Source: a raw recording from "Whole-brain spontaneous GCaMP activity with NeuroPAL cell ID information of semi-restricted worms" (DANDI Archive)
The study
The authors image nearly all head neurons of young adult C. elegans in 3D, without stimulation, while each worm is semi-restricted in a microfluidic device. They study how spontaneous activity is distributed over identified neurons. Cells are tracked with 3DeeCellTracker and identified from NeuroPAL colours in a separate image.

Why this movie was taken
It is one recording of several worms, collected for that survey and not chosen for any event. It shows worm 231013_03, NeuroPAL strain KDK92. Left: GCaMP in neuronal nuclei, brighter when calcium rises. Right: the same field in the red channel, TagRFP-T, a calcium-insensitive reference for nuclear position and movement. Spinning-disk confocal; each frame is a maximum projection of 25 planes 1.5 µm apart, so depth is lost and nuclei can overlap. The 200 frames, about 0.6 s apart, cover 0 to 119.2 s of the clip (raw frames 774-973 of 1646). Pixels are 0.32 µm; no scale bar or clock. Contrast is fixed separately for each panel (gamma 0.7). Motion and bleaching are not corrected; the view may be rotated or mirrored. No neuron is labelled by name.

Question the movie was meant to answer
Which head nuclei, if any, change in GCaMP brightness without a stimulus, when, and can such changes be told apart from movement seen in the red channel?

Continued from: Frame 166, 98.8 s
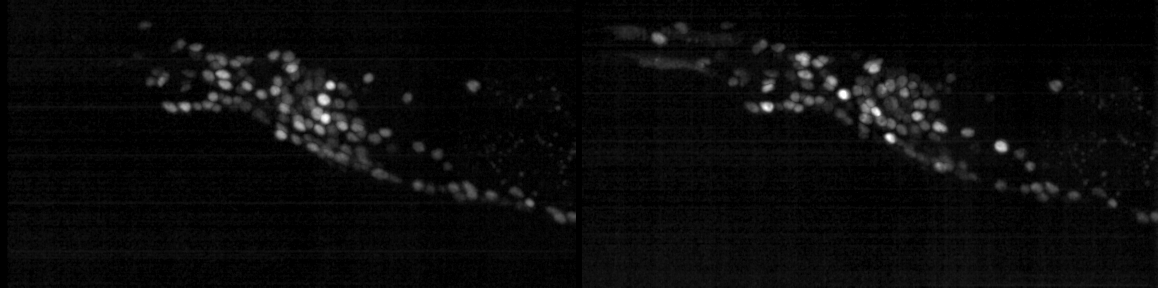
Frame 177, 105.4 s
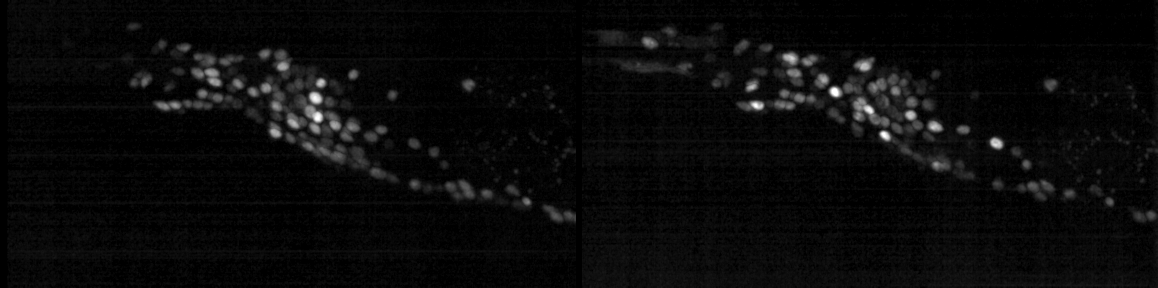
The compact neuron in the dorsal part of the main ganglia is easing down from its bout. Its GCaMP falls gradually from about 101 s, and by 105.4 s it is clearly less bright than the large nucleus beside it, though still well above its resting level. TagRFP-T shows no obvious matching loss. Calcium clearance is probably beginning to exceed entry, although a small focus change during the accompanying movement could add to the dimming. The large neuron stays bright, so the two may have shared an input when they strengthened, but they are not locked together.

Meanwhile the head creeps noseward in both channels while the ventral file moves much less. The dorsal rear neuron slides about twice as far as the bright mid-ganglion cells, reversing the shear seen in the retraction at 60.5 s. This suggests reversible deformation, probably from muscle relaxing or rebalancing, perhaps with pharyngeal movement.

The smaller of the touching pair in the middle stays bright, and no new neuron clearly activates, so this slow extension recruits no obvious response.

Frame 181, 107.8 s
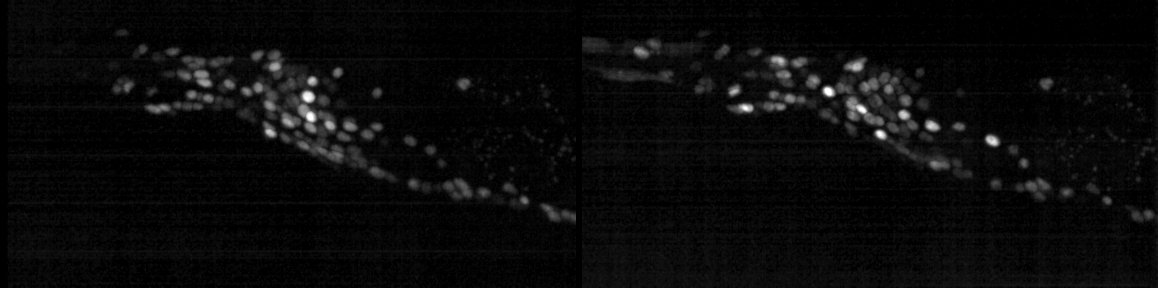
The worm is extending its head faster, and probably bending the nose slightly ventrally, without visibly recruiting new neurons. Nuclei in both channels move noseward, quickest between 106 and 107.2 s, while the ventral file barely shifts. The foremost nuclei travel two to three times as far as the cells beside the nerve ring and drift ventrally. The nose region is therefore lengthening as well as sliding, probably because head muscles are relaxing unevenly, with more tension remaining ventrally. The dorsal rear neuron again outruns the mid-ganglion cells, continuing the earlier shear.

GCaMP is largely unchanged through this deformation. The large dorsal neuron, now at the display ceiling, and the smaller middle neuron stay bright, so their calcium entry is probably sustained and does not closely follow head position. The compact dorsal neuron pauses in its decline and then resumes it, still well above rest. It does not rebound to its peak, which modestly favours calcium clearance over a passing focus change. Motor neurons may still be driving this movement, since small or slow calcium changes could go unseen over 2.4 s.

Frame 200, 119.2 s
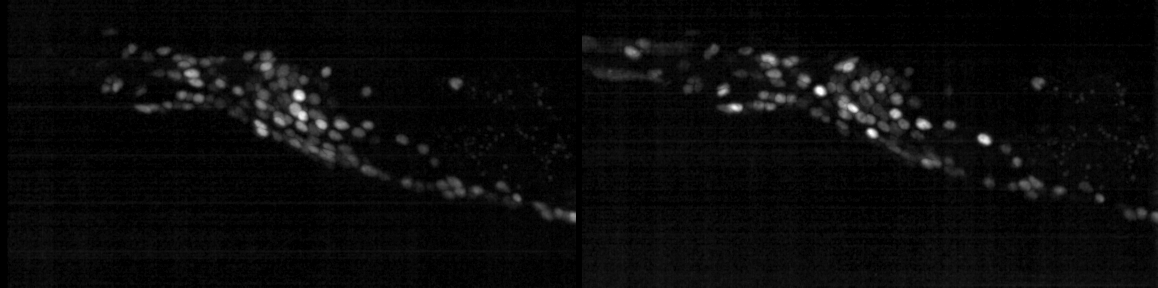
The active set thins out within the main ganglia. The compact dorsal neuron finishes its bout, dimming to near its neighbours by about 113.8-115 s, and the front-edge neuron that was active near 84 s leaves its lower plateau and falls to rest by about 115 s. Both have probably repolarized and cleared their calcium. In the middle, the smaller nucleus of the touching pair loses about a sixth of its GCaMP signal, while its larger partner, which had faded earlier, recovers slightly without matching it. Their changes remain separate, though overlap could blur the timing.

At the ventral front corner of the ganglia, ventral to the cell that was so bright at the start, one of two touching nuclei brightens until the two are similar. The large dorsal neuron stays high, so its calcium entry probably continues. TagRFP-T shows no obvious matching changes.

The cells that dominated at the start stay low, although the head has returned close to its early position, so their loss is not a matter of place in the field. Head and ventral file drift slowly noseward together, and neighbouring cells changing in opposite directions during this shared drift argue that calcium, rather than movement, drives most of the differences.

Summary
Head neurons of *C. elegans* mostly use graded potentials. Depolarization opens calcium channels, and nuclear GCaMP reports the result with delay. Without stimulation, a minority of neurons here had bouts lasting seconds to tens of seconds, set against a larger change of state that began at about 60 s.

The dorsal rear neuron rose sharply at about 4.5, 13, 21 and 32 s, each time at or within about a second before a head movement, then decayed from 37-40 s. The cell beside the nerve ring had bouts at 13-29 and 48-65 s. As the head retracted at 34-36 s, front-edge, middle and compact dorsal neurons rose over several seconds while a bright ventral-file cell and others dipped; both changes reversed as the head re-extended. A larger retraction at 59-63 s accompanied a lasting handover: the middle pair and several anterior-ganglion cells switched on while the initially bright main-ganglion and ventral-file cells ran down and did not recover. The front-edge and compact neurons were active again from 80-84 s, and a large dorsal neuron rose slowly to the end.

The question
Yes, for many nuclei. Of 59 nuclei that could be followed, 25 changed more than twofold in GCaMP and none did in TagRFP-T. The nucleus behind the brightest ring-side cell lost over 80% of its GCaMP while its TagRFP-T stayed nearly constant. The head also returned near its early position without restoring the early pattern. Such changes are separable from movement.

Limits remain. The brightest nuclei reach the display ceiling (two of them for most of the first 40-60 s), so their early steadiness is not informative. Small steps during retractions and exchanges between overlapping nuclei are less secure. Cell names and a complete list require tracked 3D traces and the NeuroPAL image.

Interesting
1. Two opposed sets changed together at about 60 s, after a smaller, reversible version at 34-46 s, each time with a retraction. The first principal component of the 33 most variable nuclei, about half of their variance, is this slow switch. In immobilized worms forward-active and reverse-active neurons oppose each other and the signal extends into the ventral cord (PMC7014571), so a motor-command switch is plausible. I am confident of the switch, not of its identity. Naming the cells, repeating the analysis on the full recording and other worms, and silencing command neurons would test it.

2. The dorsal rear neuron's four bouts each began at or just before a head movement, in differing directions, but later large movements came without one. It could drive, predict or share input with head or pharyngeal movement. Lag analysis over the full recording, then silencing or paralysis, would separate these.

3. The dorsal and ventral anterior-ganglion neurons rose together (65-73 s) and began to fall together at 80 s, but the ventral one then held a plateau while the dorsal one kept falling. They probably share input and are not tightly coupled. NeuroPAL identification, repeated bouts and gap-junction mutants would test it.

